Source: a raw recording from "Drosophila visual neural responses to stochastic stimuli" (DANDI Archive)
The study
The authors image neurons of the motion-detection circuit in the optic lobe of living fruit flies by two-photon microscopy during visual stimulation. They alter ion channel expression in single cell types to ask how the timing of excitatory and inhibitory inputs sets the speed tuning of motion detection.

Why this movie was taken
It is one of many recordings collected to measure the response dynamics of individual cell types, with and without manipulations. This is a female control fly (Tm3_GC6f, no manipulation listed). Tm3 neurons, excitatory medulla inputs to the direction-selective T4 cells, express GCaMP6f (brighter when calcium rises; excitation 930 nm). One fluorescence panel, shown in grey; scale not recorded. The clip is an excerpt, raw frames 5341-6120 of 11369, four averaged per movie frame (about 0.31 s each, 0-59.69 s, assuming 13 Hz; the series header says 3 Hz, taken to be an error). Averaging may hide fast changes. Stimulus type and times in the clip are not stored. Fixed contrast, 1 px smoothing, no bleaching correction; frames appear already motion-corrected, so black margins and jumps may occur. Stripes or uniform flicker are probably stray stimulus light. The clip was not chosen for its content and may be uneventful.

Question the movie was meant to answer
Does the calcium signal of Tm3 neurons change over time during the visual stimulus session, and if so where and how fast?

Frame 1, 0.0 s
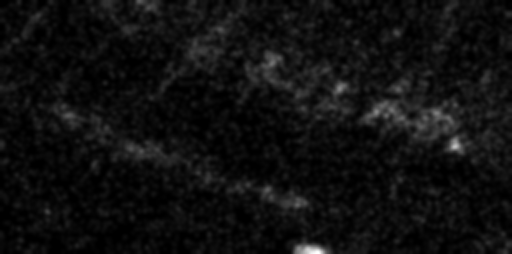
Tm3 neurons carry the brightness-increment (ON) signal through the fly's medulla. Each cell gathers input in the outer medulla, largely from L1, and sends an axon to the innermost medulla, where it excites T4 dendrites, and onward to the lobula. L1 releases glutamate and hyperpolarizes when light rises, so relief from glutamate-gated chloride channels should let Tm3 depolarize and admit calcium. Earlier work shows this is not a single synapse's doing: Tm3 ON responses vanish in GluCl-alpha mutants but survive its loss in single cell types, and GABA receptors contribute (PMC6845231). T4 combines this fast excitation with differently timed inputs, including inhibition, to compute direction. Here the fly is a control, so the recording should give the normal timing of Tm3 responses, against which channel manipulations can be compared.

At the start, Tm3 calcium is low or moderate: GCaMP6f is dim and grainy along two separate neuropil bands, with faint oblique processes that are probably neurites running between layers. One band is broken into patches, probably arbors or terminals of neighbouring columns, and is brightest toward one end; the other is thin and more continuous. They probably represent different Tm3 layers, but I cannot assign them from this view. The compact bright body at the edge could be a soma or strongly expressing neurite. Brightness also depends on expression and focus, so a single frame cannot separate resting from active cells.

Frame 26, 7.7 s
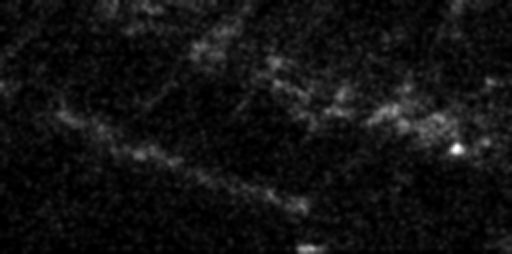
Tm3 neurons switch on together here. Both layers stay dim until 2.5 s, brighten within one averaged frame at 2.8 s and remain raised to 7.7 s, on average by about a quarter in the patchy band and a third in the thin one. Arbors far apart rise at the same moment, as expected if a visual stimulus depolarizes Tm3 cells across many columns and calcium enters, probably through voltage-gated channels. The dark background also becomes unsteady from about 2.8 s, probably stray stimulus light, which supports visual drive but is far too weak to make up the neuropil signal. Tissue movement is similar before and during the rise, so it does not explain it. Without stimulus times I cannot say that light increased.

GCaMP6f decays within tenths of a second, so five seconds of signal needs continuing calcium entry. Tm3 responds only transiently to a steady flash in earlier work (PMC6845231), so the stimulus probably keeps changing. Both layers peak near 4.0 to 4.3 s, sag at 4.9 s and partly recover by 6.5 s.

The terminal varicosity at the end of the patchy band adds brief flashes at 4.3, 6.5 and 7.7 s. They could be calcium, but this small swelling is more easily moved in and out of focus than a whole layer.

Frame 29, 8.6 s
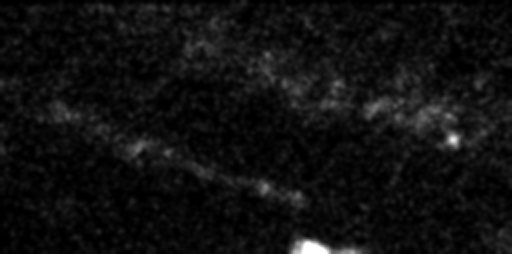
The Tm3 population switches off here. Both layers have fallen most of the way by 8.0 s and are back near their starting level by 8.3 to 8.6 s, about five seconds after they rose. A fall within a few tenths of a second is what GCaMP6f would show once depolarization ends and calcium is buffered and pumped out. The background also becomes steady, which fits the end of a stimulus.

The drop is not caused by movement: it is already large at 8.0 s, whereas the tissue jumps between 8.3 and 8.6 s, when the layers barely change further. That jump brings the edge body from almost out of view to intensely bright, so its brightening cannot be read as calcium influx; it is probably a soma or thick, strongly labelled neurite. Fly brains often move with muscle contraction or pumping of gut and hemolymph, but the cause here is unknown.

The terminal varicosity does not follow the population: it dims at 8.3 s and is bright again at 8.6 s, after the layers have gone quiet. High indicator content brought into focus explains this at least as well as calcium.

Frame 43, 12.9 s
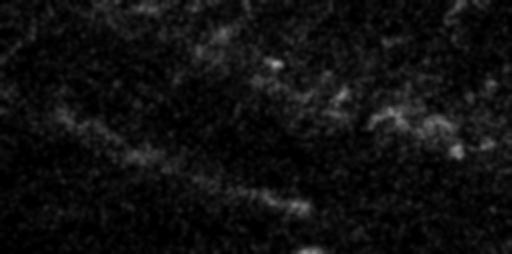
Tm3 cells rest between responses here: both layers hold their low level for the whole interval, varying by only a few per cent. The tissue keeps moving meanwhile, with the edge body almost as enlarged at 9.8 s as at 8.6 s, so depth and position changes of this size barely alter the signal averaged over a layer. That makes the five-second rise that ended near 8 s hard to blame on focus. Movement does change texture: the neuropil alternates between diffuse (11.4 s) and crisp (12.9 s, with arched arbors resolved in the patchy band), and fine oblique neurites come and go.

The terminal varicosity keeps fluctuating although the population is quiet: it dims by 9.2 s, brightens at 10.8 s, spreads at 11.4 s and is compact again at 12.3 s. It is more likely a stable, indicator-rich swelling moving through focus, perhaps with calcium fluctuations on top. A mid-band spot stands out at 12.9 s but is faintly visible earlier, so it may be refocused or newly active.

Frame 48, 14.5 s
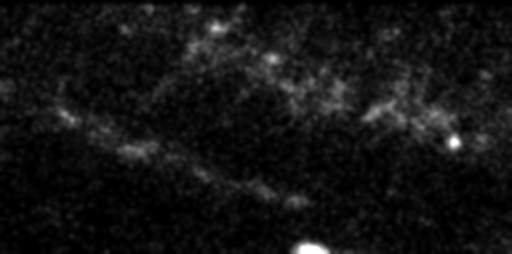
Tm3 neurons switch on together for a second time. Between 12.9 and 13.2 s both layers jump, by roughly a third, and they stay raised to 14.5 s. Arbors across the whole patchy band and the length of the thin band take part, and the background becomes unsteady again soon afterwards. The onset comes about 10.4 s after the first one at 2.8 s, which suggests a repeating stimulus that drives Tm3 cells in many columns at once. A depth change is a poor alternative, because the preceding rest showed that similar movement leaves both layers flat.

The mid-band swellings join in. The spot noted at 12.9 s rises further at 13.2 s and stays bright, and a second one flares for a single averaged frame at 13.2 s, which could be a sharp onset transient in one neurite. Fine neurites running from the patchy band toward the thin one, probably Tm3 axons linking layers, become visible by 13.5 s; calcium in the axons and a small depth change could both contribute.

The terminal varicosity lags the population: it is dim at 13.2 s, brighter at 14.2 s and brightest at 14.5 s as the tissue shifts, so its rise may mix calcium with sharper focus.

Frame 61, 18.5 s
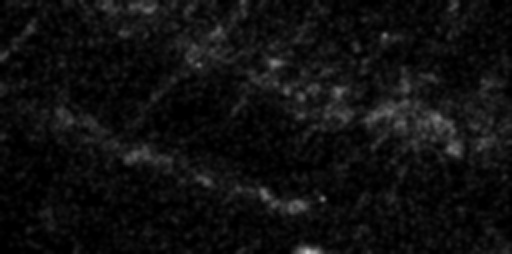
The second Tm3 response continues and then ends here. Both layers stay well above rest to 17.5 s, apart from a shared dip near 15.4 to 15.7 s, and have fallen close to baseline by 18.2 s. The response therefore lasted about five seconds, like the first, and its end again takes only a few tenths of a second, consistent with GCaMP6f decay after calcium entry stops. The dip affects both layers, so it could be a change in the stimulus itself, though stray light and movement may add to it. The background settles as the signal falls, which again points to a stimulus ending.

The terminal varicosity follows its own course: bright at 14.8 and 15.1 s, much weaker at 15.4 and 15.7 s, briefly bright again at 16.0 s, then lower to 18.5 s. Its first drop matches the population dip and coincides with tissue movement, so calcium and focus cannot be separated.

An oblique neurite far from the varicosity is clearer from 15.1 s on. Tm3 axons should also fill with calcium during a response, so its appearance need not mean that the depth changed.

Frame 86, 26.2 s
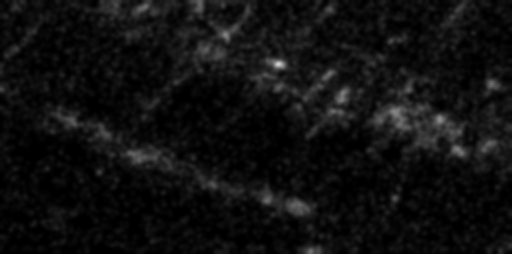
Tm3 cells rest until 22.5 s and then respond together for a third time. Both layers begin to rise at 22.8 s, jump by 23.1 s to about a third above rest or more, and remain raised to 26.2 s, falling slowly from their early peak. The onset comes about 10 s after the one at 13.2 s, so the population is following a regular cycle of roughly five seconds active and five seconds quiet. That regularity, with unsteady background light in each active spell, makes a repeating visual stimulus the likely cause. The gradual decline suggests partial adaptation while the drive continues.

The mid-band swelling rises with the layers, to about twice its resting brightness at 23.1 s, and fades as they do. Sharpening alone is therefore not needed to explain it, although new oblique neurites at 26.2 s show that depth still varies.

The terminal varicosity behaves differently: while the population is quiet it flashes at 19.7, 20.9 and 22.5 s, each time for one averaged frame, and it is unremarkable at the onset. Two of these flashes fall on tissue shifts, so brief passages through focus are as plausible as local calcium entry.

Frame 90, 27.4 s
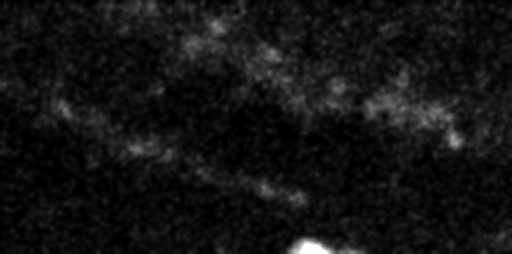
The Tm3 population is still active here, late in its third response. The patchy band stays well above its resting level and even strengthens to 27.4 s, while the thin layer is raised at 26.8 to 27.1 s and slips slightly at 27.4 s. About four and a half seconds after onset, this means calcium is still entering cells in many columns. Part of the last rise in the patchy band may come from the strong tissue shift at 27.4 s, since the arbors lose contrast and the edge body enlarges then.

The terminal varicosity brightens modestly, from dim at 26.5 and 26.8 s to clearer at 27.1 and 27.4 s. This coincides with the patchy band's gain and with movement, so it is weak evidence of separate activity in this neurite.

The mid-band swelling is fainter than at 26.2 s and becomes a diffuse patch by 27.4 s. It had peaked at the start of this response, so adaptation could explain a gradual fall, but fine neurites disappear over the same interval and defocus probably contributes.

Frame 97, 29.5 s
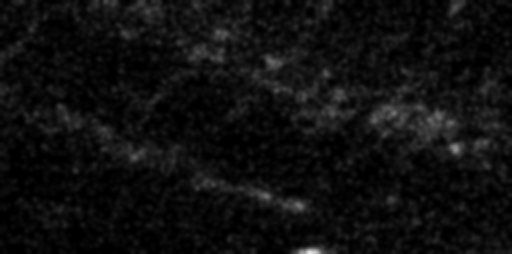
The third Tm3 response ends here. Both layers drop between 27.4 and 28.0 s, after about five seconds of raised signal, and then stay at rest to 29.5 s. The fall is complete within two averaged frames, fast enough to be limited mainly by GCaMP6f's own decay, and it appears in arbors far from the varicosity as well as near it. Oblique neurites reappear between the layers from 27.7 s, so the plane is still shifting, but a loss of focus would not restore the same resting level each time. The drop is better read as calcium falling when the stimulus stops.

The terminal varicosity outlasts the population by a little: it is compact and fairly strong from 27.4 to 28.0 s, softer by 28.3 s, dimmest at 29.2 s and slightly crisper at 29.5 s. The lag could reflect slower clearance or later calcium entry in this neurite, or a slow drift through focus. Its brightness outlasts the displacement at 27.4 s, since the edge body has already shrunk by 27.7 s, so a single shift does not explain it.

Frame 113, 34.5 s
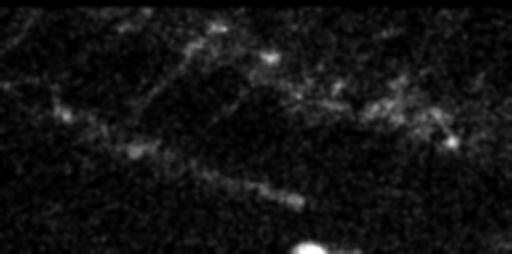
Tm3 neurons switch on together for the fourth time. After resting to 32.6 s, both layers climb from 32.9 to 33.5 s and remain raised to 34.5 s, with the thin layer slightly below its peak by then. The onset keeps the ten-second interval seen before. This recurrence is strong evidence for a repeating visual drive shared across columns, since movement follows no such rhythm. The two layers rise together at this sampling, as expected when the same Tm3 cells branch in several layers.

The mid-band swellings rise with the population. One overshoots at 32.9 to 33.2 s and drops at 33.5 s before recovering, while the brighter one stays high through 34.5 s, so the signal is not just a brief flare.

The terminal varicosity follows a different course: fairly bright from 30.5 to 32.3 s, dim at 32.9 and 33.2 s as the layers strengthen, recovering at 33.5 s and bright at 34.5 s. A thin stalk joining it to the neighbouring arbor at 30.5 and 34.5 s shows that it is probably a swelling on a Tm3 neurite. The stalk sharpens with it at 34.5 s, so focus explains part of that last brightening.

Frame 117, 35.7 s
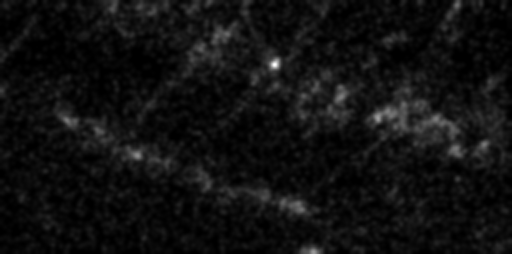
The fourth Tm3 response continues here, with a gradual decline. Both layers remain well above rest at 35.7 s, nearly three seconds after onset, but are weaker than at their peak near 33.5 s. Signal that outlasts GCaMP6f's decay so clearly means calcium keeps entering, while the slow loss suggests that Tm3 cells or their inputs partly adapt to the stimulus.

Fine neurites keep changing as the tissue moves: the varicosity's stalk is lost after 34.5 s, an oblique process reaches from the distal arbors toward the thin layer by 35.4 s, and by 35.7 s others appear on the patchy band's opposite side, some converging near the mid-band swelling. These probably link arbors with other layers or with somata, though I cannot trace any to a single cell. The mid-band swelling stays bright like the rest of the active population, although it also sharpens at 35.7 s.

The terminal varicosity is bright through 34.8 s, then broadens and dims to 35.7 s. Falling calcium may contribute, but the broadening and lost stalk favour defocus.

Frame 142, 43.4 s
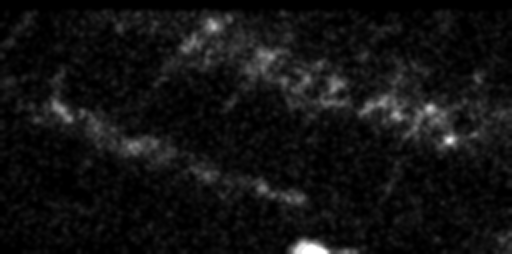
One Tm3 response ends and the next begins in this interval. Both layers stay raised to 37.5 s, fall to rest by 38.2 s, remain flat to about 42.2 s, then climb steeply from 42.8 to 43.1 s and are still bright at 43.4 s. The fourth response again lasted about five seconds, and the fifth onset keeps the ten-second cycle. Common drive across columns, probably from the repeating stimulus, accounts for this better than focus: the edge body enlarged just as much at 40.0 s without any such brightening, and the layers have already risen at 43.1 s, before the largest shift at 43.4 s. That shift does make the arbors crisper.

The mid-band swelling follows the population: distinct at 36.9 s, reduced during the rest, and brighter again by 43.1 s. Small changes within the rest, such as dimmer at 40.9 s and clearer at 42.2 s, fit movement.

The terminal varicosity is less regular. It flashes at 37.5 s, is dim near 38.2 to 38.5 s, strengthens around 40.6 s while the layers are quiet, and is brightest at 43.4 s, when calcium and sharper focus coincide.

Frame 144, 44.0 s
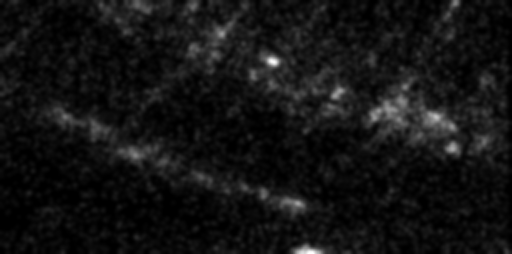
The fifth Tm3 response persists, with a brief shared dip. Both layers weaken at 43.7 s and recover at 44.0 s, when the patchy band is as bright as at 43.4 s and the thin layer nearly so. The signal never returns fully to rest. A dip of about one averaged frame could be a pause in the drive, since GCaMP6f can fall and rise that quickly, or a moment of poor focus as the tissue swings back from its displacement at 43.4 s. Both probably contribute, because the arbors nearest the varicosity also change pattern: crisp arches and a branch give way to a clumped patch. Such a swap shows that depth changed, but it does not cancel the response, as the recovered signal comes from a different displacement.

The mid-band swelling grows from 43.7 to 44.0 s as the layers recover, so it probably shares their calcium rise, though the edge body shrinks at the same time. The terminal varicosity softens at 43.7 s and recovers only partly; falling calcium may contribute, but it cannot be separated from defocus here.

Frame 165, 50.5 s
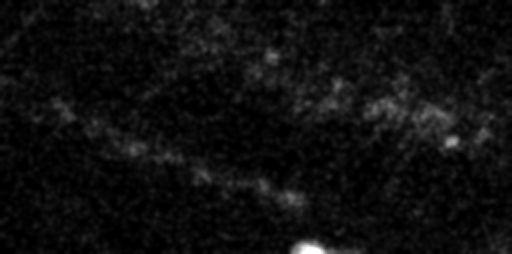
The fifth Tm3 response ends here, and the population then rests. Both layers stay raised, with fluctuations, to 46.8 s and fall over about a second to near baseline by 48.0 to 48.3 s, then stay flat to 50.5 s. This is an offset after roughly four to five seconds of activity, not a slow slide: calcium entry probably stops with the stimulus, and the remaining signal clears. Parallel neurites spanning the gap between layers, probably Tm3 axons, are visible at 46.2 s and lost by 50.5 s; falling calcium could dim them as well as a change in depth.

The mid-band swelling is strongest while the population is active, peaking at 45.8 s and again at 46.8 s, and loses brightness as the layers switch off. Its diffuse look at 49.2 s is therefore mostly the resting state, with some defocus.

The terminal varicosity is out of step. It is dim at 45.5 to 45.8 s while the layers are active, brightens for a moment at 46.8 s, is dim again at 47.4 to 48.0 s, and recovers to a compact spot at 50.5 s although the layers are quiet. That independence suits a small structure moving through focus, but separate calcium regulation is possible.

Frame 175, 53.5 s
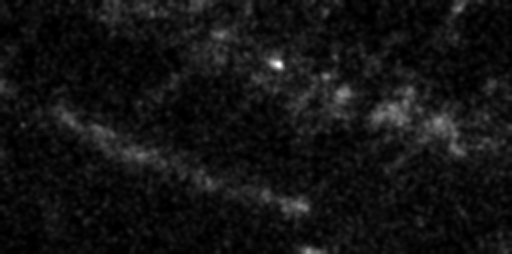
Tm3 neurons switch on together for the sixth time. Both layers stay at rest to 52.6 s, begin to rise at 52.9 s and are strongly raised by 53.2 to 53.5 s, about ten seconds after the previous onset. Six onsets at this spacing leave little doubt that the population is driven periodically, probably by the visual stimulus; the background light becomes unsteady again from 53.2 s. The tissue position changes through the rise, and different arbor outlines appear, but the layers brightened just as reliably at other displacements.

The mid-band swelling rises with the population, climbing from 52.9 s to its brightest and most compact at 53.5 s. Its small earlier rise at 52.0 s, with a drop by 52.3 s, came during rest and with changing oblique neurites, so that one fits focus.

The terminal varicosity goes the opposite way: bright through 52.6 s, weaker at 52.9 s and only a dim extension of its neighbouring arbor by 53.5 s. Falling calcium is unlikely while the rest of the population is being excited, and its altered shape favours defocus.

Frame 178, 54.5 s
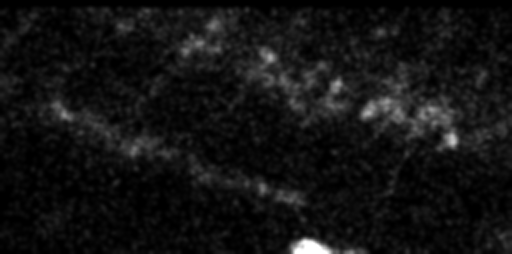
The sixth Tm3 response reaches its height here. The patchy arbors and the thin layer both peak at 54.2 s, about a second after onset, and remain raised at 54.5 s. They rise together again, so calcium is entering the same cells in more than one layer, and arbors far from the varicosity take part. The thin layer starts to decline first, which could be adaptation or the tissue shift at 54.5 s.

The two brightest swellings part company. The mid-band swelling holds through 54.2 s with the population, then softens at 54.5 s as the edge body enlarges, so movement probably explains its last step. The terminal varicosity re-forms from a dim extension at 53.5 s into a compact spot by 53.8 s and is bright at 54.2 and 54.5 s. It may be sharing the population's calcium rise, but its change of shape means that part of the gain is better focus. Oblique neurites that appear at 53.8 s and a fine process below the varicosity at 54.5 s confirm that the plane is moving while the response runs.

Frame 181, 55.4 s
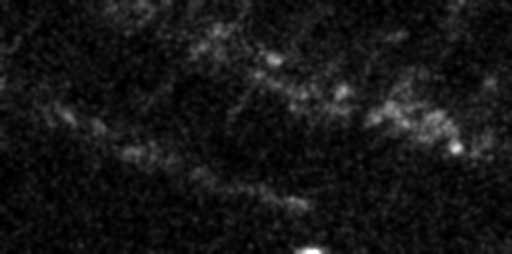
The sixth Tm3 response continues. The patchy band is far above rest at 54.8 and 55.4 s with a partial dip at 55.1 s, and the thin layer follows the same course, dropping more deeply at 55.1 s and recovering at 55.4 s. A dip shared by both layers, followed by recovery within an averaged frame, could reflect a pause in a changing stimulus; blurring of the arbors at 55.1 s shows that focus adds to it. The population is therefore still being driven more than two seconds after onset.

The terminal varicosity strengthens from 54.5 to 55.1 s as the nearby arbors dim, then slips slightly by 55.4 s as they regain signal. Calcium in one neurite could produce this opposite course. However, the swelling also becomes rounder and loses the small side extension it had at 54.5 and 54.8 s, so the plane may simply be cutting through its centre. The mid-band swelling stays above rest but below its earlier peak, as the edge body shrinks. An oblique neurite from the distal arbors toward the thin layer fades by 55.4 s while another emerges beneath the mid-band arbors, consistent with continuing small depth changes.

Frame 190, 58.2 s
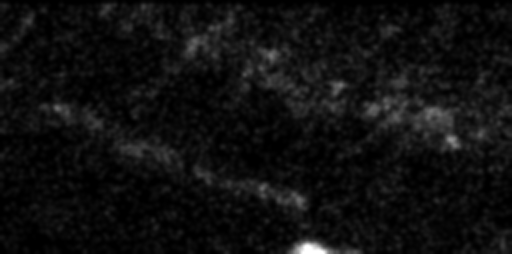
The sixth Tm3 response winds down here, and the terminal varicosity falls with it. The patchy band drops from 55.7 to 56.3 s, lingers a little above rest to 57.5 s and is close to baseline by 58.2 s. The thin layer falls in step, with a small partial recovery near 56.9 s. Calcium entry therefore weakens earlier in this response than in most others, and the last part clears about five seconds after onset. A stimulus that fades or changes content could do this, as could adaptation.

The varicosity is exceptionally bright at 55.7 and 56.0 s, still strong at 56.3 s, softer at 56.6 s and barely distinct at 57.2 s, with only a partial return by 58.2 s. Its fall over about a second accompanies that of the population, which favours a share of real calcium decline. The edge body is large at both 56.0 and 57.2 s, so displacement alone does not set its brightness, although oblique neurites at 57.2 and 57.8 s show that depth may differ.

A small patch in the arbors nearest the mid-band gap flares at 56.0 s and weakens by 56.3 s, a possible brief transient, but it coincides with a tissue shift.

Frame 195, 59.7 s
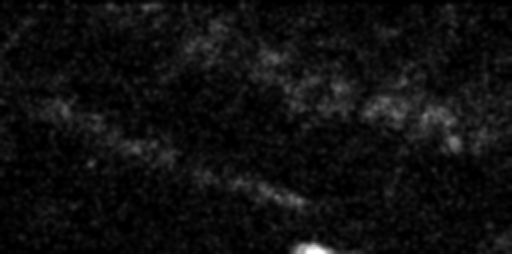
Tm3 cells are at rest as the clip ends. Both layers stay at their low level from 58.5 to 59.7 s, as in the quiet part of each earlier cycle, and the resting level is close to that at 0.0 s. The population has therefore recovered fully between responses, with no sign that calcium builds up or that bleaching dims the indicator noticeably.

The terminal varicosity shows only a small rise on this quiet background. It becomes rounder by 58.8 s, is brightest at 59.1 s, then drops at 59.4 s and is broad and soft at 59.7 s. GCaMP6f could fall that fast after brief calcium entry. However, the drop coincides with a tissue shift that enlarges the edge body, and a crossing process and arched arbors resolve nearby at 59.4 s, so a change of depth explains it at least as well. A compact mid-band spot follows the same course, distinct at 58.8 and 59.1 s and diffuse afterwards, which also favours movement.

The six earlier episodes are different in kind: they raised both layers for several seconds at regular intervals, whatever the displacement. Responses shorter than an averaged frame could still be hidden.

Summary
Tm3 neurons carry ON signals from the outer medulla to T4 dendrites. In earlier work their ON responses depended on glutamatergic inhibition through GluCl-alpha, with GABA receptors contributing, distributed over several synapses (PMC6845231). Here the Tm3 population alternated between about five seconds of raised GCaMP6f signal and five seconds of rest. Both layers rose together near 2.8, 13.2, 23.1, 32.9, 43.1 and 52.9 s, and each time returned to nearly the same resting level. The thin layer and patchy arbors gained about 25 to 40% on average, distal arbors about half, and a mid-band swelling about 70%. Tissue movement was just as large during rest, lacked the ten-second rhythm and does not explain the rises. The dark background was unsteady mainly during active spells, probably stray stimulus light, and two other control flies show a ten-second cycle too. A repeating visual stimulus is therefore the likely driver. A varicosity at the end of the patchy band flickered more independently, and focus probably explains much of that.

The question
Yes. The Tm3 calcium signal changes across both layers in a regular ten-second cycle (0.1 Hz, if the 13 Hz frame rate is right). It rises within about 0.3 to 0.6 s, is about 40% above rest early in the active spell, sags to about 22 to 25% late in it, and falls within roughly 0.3 to 1 s at the end; the sixth response faded earlier and more gradually. Both layers rise together at this sampling. The stimulus type and times are not stored, so the movie cannot show whether light increments cause the rise, nor give the latency. Averaging four frames may hide faster responses.

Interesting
1. The raised signal lasts about five seconds, although Tm3 responds only transiently to a steady five-second flash in earlier work (PMC6845231). Changing light, such as flicker or motion, may keep re-exciting the cells, which would also suit the unsteady background and the shared dips within responses. Confidence is moderate. Comparing a steady step with noise or gratings of equal mean light, with logged frame times, would test it.

2. Responses sag by roughly 40% within each active spell and recover fully during rest. This could be contrast adaptation in Tm3, adaptation in its inputs, or a change in the stimulus. Confidence in the sag is high, in its cause low. Repeating one stimulus at several durations while imaging L1 and Tm3 would separate these.

3. The terminal varicosity flashes, often for one averaged frame, both during population responses and at rest (19.7, 20.9 and 22.5 s). It may be a Tm3 neurite with its own calcium entry, or an indicator-rich swelling crossing focus. Confidence in calcium is low. A calcium-insensitive red marker and fast volume imaging would decide.

